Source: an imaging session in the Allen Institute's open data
# Cholinergic axons in motor cortex go from steady to pulsed as a mouse stops winning

For the first three and a half minutes of this session a mouse won every trial, and the acetylcholine-releasing axons in its motor cortex hardly paused. They barely responded to the start of a trial. A quarter of an hour later the mouse was losing every trial, and the same axons answered each start with a large, reliable surge.

Much of the explanation lies between the responses. The axons had begun to fall quiet whenever the mouse was still, so each event lifted them from a lower level. Their active periods coincided with movement and with bursts in the surrounding cortex, and those bursts did much of the work of earning the later rewards. All of this comes from one 18-minute task in one mouse, and all of it is correlation.

## The circuit and the task

Cholinergic neurons in the basal forebrain send thin, branching axons throughout the cortex. Other work has given them two roles. They broadcast behavioural state, rising with movement and pupil size in step across millimetres of cortex (Collins and colleagues, eLife, 2023). They also fire briefly to rewards and the cues that predict them, more strongly when a reward is surprising (Hegedüs and colleagues, iScience, 2022). The second role makes them a candidate teaching signal.

Here a four-month-old male mouse carried a green calcium indicator, jGCaMP8s, in cholinergic axons, delivered by a virus at basal forebrain coordinates. Its cortical neurons carried a red one, jRGECO1a. A two-photon microscope followed both, 19 times a second, in a patch of primary motor cortex about 0.55 mm wide. The patch held 147 clearly active neurons, presumably excitatory cells of layer 2/3, although the depth was not recorded.

One of them, the conditioned neuron, controlled a water spout. Each trial began with the spout withdrawing, followed 0.18 seconds later by a tone. The neuron's fluorescence then drove the spout back towards the mouth, with a lag of about a quarter of a second. If the spout arrived within ten seconds, a lick released water. Mice typically learn this task within minutes, raising the chosen cell's activity more than its neighbours' (Daie and colleagues, bioRxiv preprint, 2026).

The task was made harder twice. At trial 17 the spout's sensitivity to the neuron was cut to 47% of its starting value, and at trial 26 to 29%. The mouse won all of the first 25 trials, 27 of the next 30, 24 of the next 38 and none of the last seven.

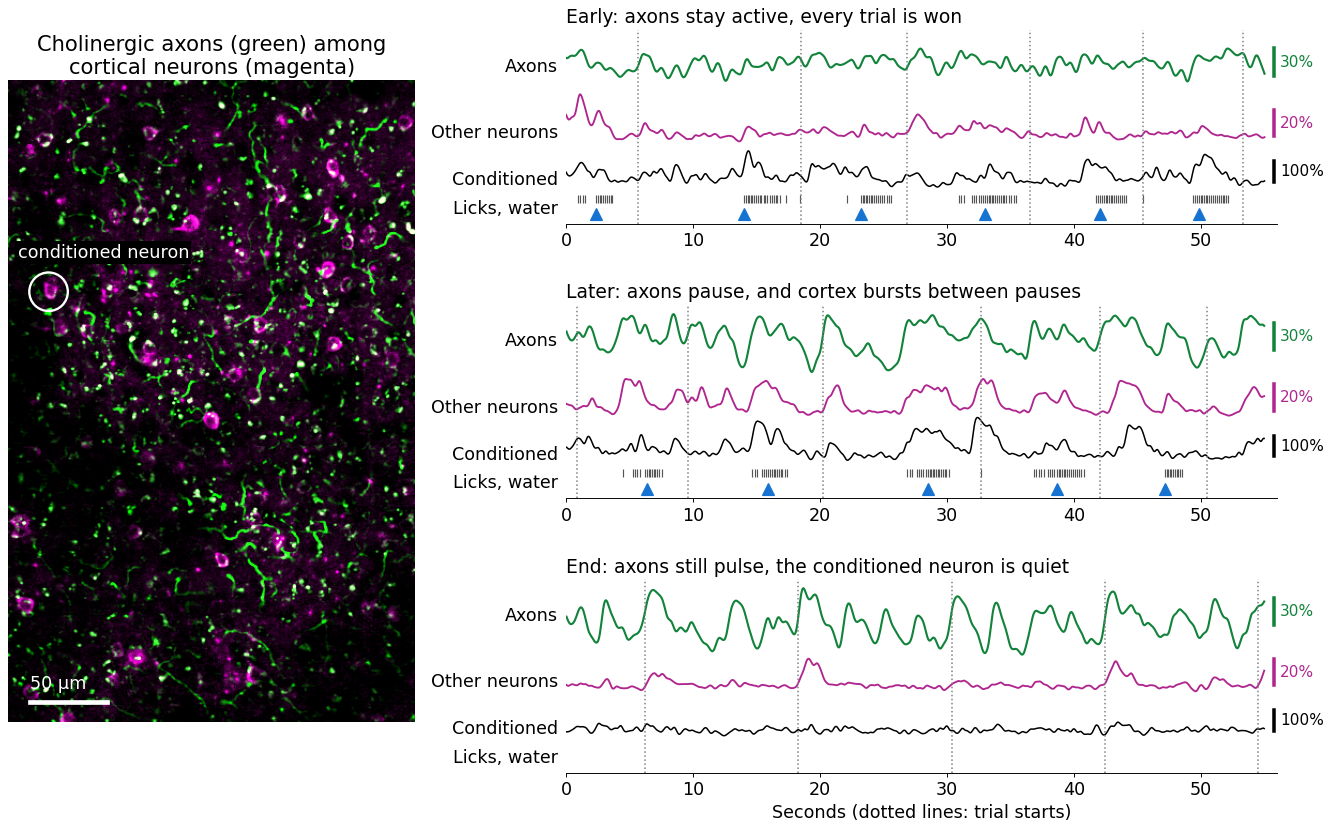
The picture shows the axons threading among the cell bodies, beside three stretches of activity. The axons are pooled into one signal, given as a percentage above or below its session average, with changes in percentage points. These percentages depend on how much glow counts as background, and could be nearly twice as large with the same pattern. Neuronal activity is given as a percentage above each cell's baseline, and ± marks a standard error.

Axons in the left and right halves of the patch correlated at 0.79, although single axons were not followed. Tissue movement does not explain their signal: during cortical bursts they brightened by 18 points, while inert fluorescent specks beside them dimmed slightly. No pupil or body recording was available, so small shifts of the brain stand in for the animal's movements.

## 1. Steady cholinergic activity breaks into pulses

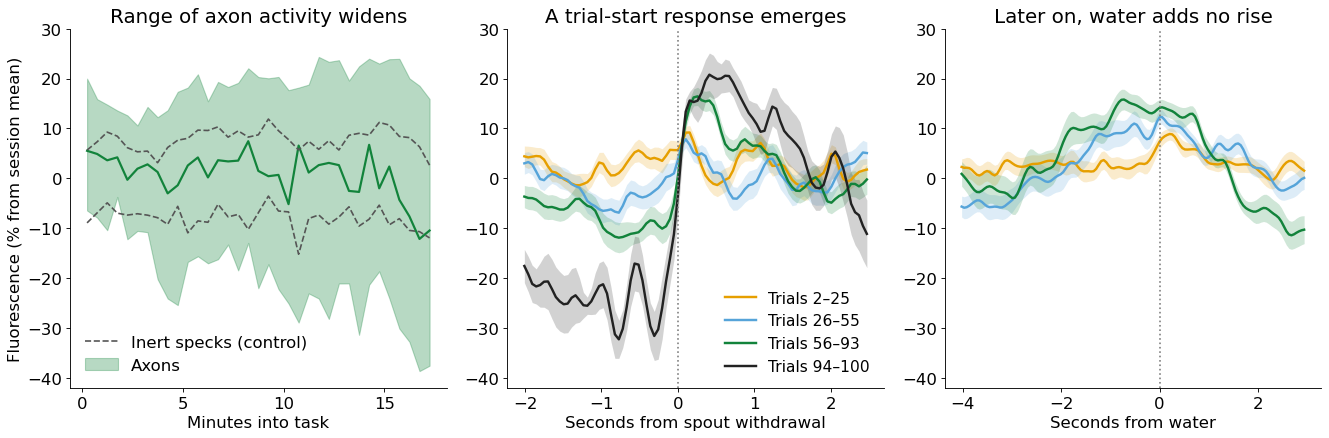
In the first 25 trials the axons spent nine-tenths of their time between −10% and +14% (left panel, shaded band). In trials 56 to 93 that range ran from −24% to +22%, and in the last seven trials from −37% to +18%. Deep pauses, below −15%, filled 1% of the early period, 18% of the later one and 43% of the last. They were already appearing in trials 26 to 55, while the mouse still won nine times in ten.

The average hardly moved until the end. It was +3% early, 0% later and −11% in the final run of misses.

Fading of the indicator does not explain this. With no allowance for fading, the peaks fell by only 3% between the early and later periods, while the troughs fell by 24%. The range of the inert specks barely changed.

The mouse did become stiller, but the axons also treated stillness differently. After a second without movement they sat at −3% early in the session and at −14% later.

A plausible mechanism is that the basal forebrain receives two drives: a brief one accompanying each movement, and a sustained one reflecting thirst or alertness. Early on, the sustained drive would fill the gaps between movements. In keeping with waning motivation, licking after each reward fell from a median of 15 licks to 10. Satiety, fatigue and the harder task advanced together, however, and this session cannot separate them.

## 2. A response to the trial's start grows as the session wears on

In the half second after the spout withdrew, the axons changed by 0 ± 2 points in trials 2 to 25, with only a fleeting rise (middle panel). They rose by 9 ± 2 points in trials 26 to 55, by 25 ± 3 in trials 56 to 93, and by 42 ± 6 in the last seven. The growth followed elapsed time more than failure. Through 14 straight wins, in trials 65 to 78, the response was still 23 ± 5 points.

About two-thirds of the growth came from a lower starting level, which sank from +4% to −24%. The remainder came from a higher level afterwards, which climbed from +4% to about +18%, largely because the response lasted longer. The mouse's flinch at the start grew alongside it.

The axons were fast. They rose within about a tenth of a second of the withdrawal, before the tone sounded, so the sound or feel of the moving spout was their probable trigger. They did not need a large flinch: in the third of later trials with the least movement, they still rose by 12 ± 3 points. In the cortex, 26 of 147 neurons reliably increased their activity at the start.

A cue response that grows over trials is often read as a learned prediction of reward. Here it was largest when the cue had stopped leading to reward. It more probably reflects an alerting reaction, which has most effect in an animal that has drifted into rest.

## 3. The axons rise with the reach for water, and water adds little

In the first 25 trials the axons rose by 5 ± 2 points when water arrived (right panel). In the 51 later rewarded trials they were already at +12% in the preceding second, and water changed them by 0 ± 2 points.

This resembles a signal moving from a reward to its predictor, but the timing of licking offers a simpler account. Early on, the tongue first touched the spout a median of 0.5 seconds before water. Later it did so 1.4 seconds before, as the spout crept in. When licking began less than half a second before water, mostly in early trials, the axons rose by 14 ± 4 points at delivery. When it began more than a second before, they changed by −2 ± 1.

Six licking bouts that earned nothing took the axons to +19%, much like the +18% at the start of later bouts that did pay. The two still looked alike when water would normally have come. Running out of time on a miss produced no surge.

Just before the mouse acted, the axons first dipped by about 7 points, probably the pause that precedes a new bout. They then reached half their rise about 0.2 seconds before the first tongue contact, as the brain began to move. The cortical population reached that point at contact, and the conditioned neuron about 0.1 seconds after it.

In the last second before water, 78 neurons were more active than between trials, partly because cortical activity is what brought the spout in. After water, only 13 rose further and 17 fell.

These axons thus behaved more like the movement-state signal described in visual cortex (Yogesh and Keller, eLife, 2024) than like a report of success. That does not rule out reward coding. The approaching spout made water predictable, which is known to weaken cholinergic reward responses. A few extra spikes could also hide in an indicator that was already bright.

## 4. The cortex bursts when the axons are active and the mouse moves

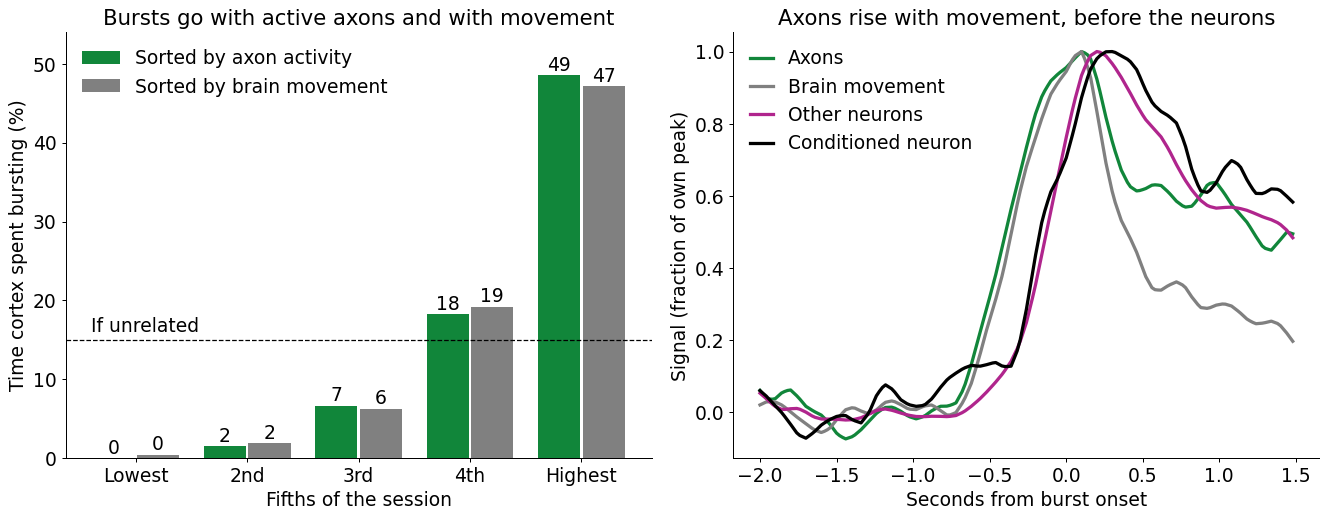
The cortical population produced 153 bursts, defined as excursions into roughly the top 15% of its average activity. A typical burst lasted 0.8 seconds and clearly recruited about a fifth of the neurons.

Bursts never occurred in the fifth of the session when the axons were least active, and filled half of the fifth when they were most active. In all, 96% of burst time fell when the axons were above their median, against at most 58% when the two records were slid out of register. Brain movement sorted the bursts just as sharply, so this does not show that acetylcholine permits them.

The relationship was widespread among cells but modest in each. Of the 147 neurons, 136 rose and fell with the axons, with a median correlation of 0.22, and none reliably did the opposite. Under a stricter allowance for glow from surrounding tissue, 101 followed the axons and a few opposed them.

In isolated bursts away from trial starts, the axons reached half height about 0.3 seconds before the neurons. This lead is weak evidence that acetylcholine starts a burst. The two indicators differ in speed, and brain movement began at almost the same moment as the axons' rise.

Movement was in fact the best single predictor of the population's activity. It accounted for 63% of the variation in held-out stretches of the session, whereas the timing of trial starts and rewards accounted for 14%. Movement, licking and task events together reached 64%, and adding the axons raised this to 71%. The likeliest arrangement is a common command to move that reaches both basal forebrain and cortex. Acetylcholine may then make the cortex easier to recruit, or the axons may simply register movements too subtle to shift the brain.

Acetylcholine makes neurons in visual cortex less correlated with each other (Yogesh and Keller, 2024). Here the average correlation between pairs was 0.06 while the axons were steady and 0.12 once they pulsed. But it returned to 0.06 in the final trials, when the axons were least active. Correlation here seems to follow shared bursts more than the cholinergic level itself.

## 5. The conditioned neuron recovers from an early lull, then gives no more

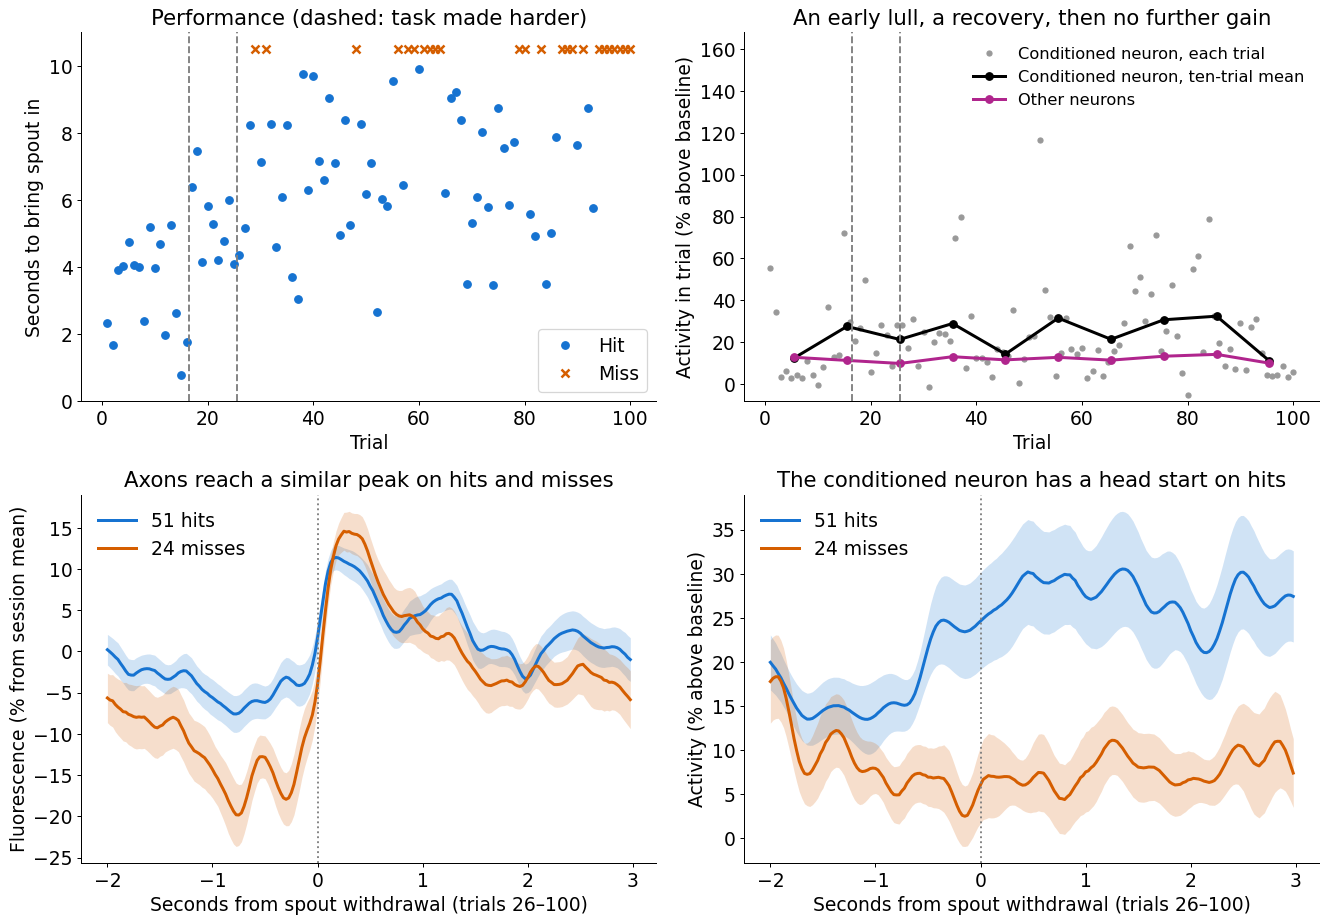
The conditioned neuron's activity during trials rose from 11% in the first ten to 27% in trials 11 to 93 (upper right). That was among the three largest increases in the patch, and the typical neighbour did not change. On its face this is the standard result of rapid, selective learning.

Three observations complicate it. First, the cell hardly needed to learn at that stage. In trials 3 to 10 it was nearly silent, yet the spout arrived in about four seconds. The threshold lay so close to the cell's resting brightness that measurement noise could supply about nine-tenths of the drive.

Second, the cell had been active both during rest before the task and in the first two trials. Much of its rise was a recovery from a brief silence.

Third, its neighbours were shifting too. About 56 seconds into the task, as its transients returned, 16 neurons sharply reduced their activity, from 33% to 9%, and 13 others switched on, while the axons held at +4%. The new group subsided within about 35 seconds, yet the conditioned neuron stayed active. Nor was the switch unique. Near the eleventh minute the silenced group returned for about 20 seconds, in a change of similar size. My guess is that these ensembles belong to different postures or movements, which could alter a chosen cell's activity with no change at any synapse.

When the task became harder, the neuron gave no more. It averaged about 30% in trials 11 to 16, before either cut, and 27% in trials 26 to 93. Median time to success lengthened from 4.1 seconds in the first 25 trials to 6.4 seconds afterwards.

The cell worked as part of the crowd. Its correlation with the rest of the population, 0.66, ranked fourth of 147. During the earlier rest it was already the most strongly coupled of 40 cells monitored. In later hits, population bursts supplied about three-fifths of its drive to the spout. One occurred in the two seconds before 78% of those rewards, compared with 44% of arbitrary moments, but over half of these began after the tongue first touched the spout. The mouse probably won through movements, including the reach itself, that recruited an existing ensemble containing this cell.

## 6. Misses begin with a full cholinergic response and a quiet neuron

From trial 26 onward, the axons reached +10% at the start of hits and +13% at the start of misses (lower left). Whatever failed on a miss, the start of the trial had still reached the cholinergic axons.

The conditioned neuron differed before the trial had even begun (lower right). In the preceding second it averaged 22% before hits and 5% before misses, a difference that held after allowing for time in the session and the previous outcome (p = 0.004). The gap was absent a second earlier, so it may be just a head start, with activity spilling into the trial and moving the spout. The axons were also lower before misses, but time in the session could account for that (p = 0.10). Once under way, hits spent 27% of their time in population bursts and misses only 4%, as expected when bursts move the spout.

The previous trial mattered little to the axons. Their level just after the start was no different following a miss than following a hit, once the slow trend was allowed for. Outcomes did come in runs, with 79% success after a hit and 43% after a miss. Without the final losing streak, that gap narrowed to 80% against 59% and was no longer reliable. A slowly drifting state explains the runs as well as any reaction to failure does.

In the last seven trials the neuron supplied only about a fifth of the drive needed, and the mouse never touched the spout, which was probably out of reach. The axons pulsed about 16 times a minute, up from 12 in trials 26 to 93, while cortical bursts fell from about ten a minute to three. Only 4 of 22 pulses came with a burst, all just after a trial's start, compared with 84 of 145 before. These late pulses were lower and came with less movement, which accounts for over half of that drop. The conditioned neuron was still healthy, since it produced large transients again within half a minute of the task's end.

Some failures belonged to the apparatus. The neuron's resting fluorescence faded by about a fifth against a fixed threshold, which quietly made the task harder still. Without that fading, about a quarter of the misses would have accumulated the drive of a typical hit. Fading cannot explain the loss of bursts across the population, though it may have helped to discourage the mouse.

## What this suggests about acetylcholine and learning

In this patch of motor cortex, high cholinergic activity accompanied nearly every population burst but did not guarantee one. It marked alerting and action, and in a handful of comparisons it did not distinguish paid licking from unpaid.

If acetylcholine helps this kind of learning, it may do so by opening periods in which active synapses can change, leaving another signal to say which attempts succeeded. This session cannot test that, because the conditioned neuron's one rise may not have been learning at all. Holding the axons active late in a session, or silencing them early, would show whether their steady activity matters.

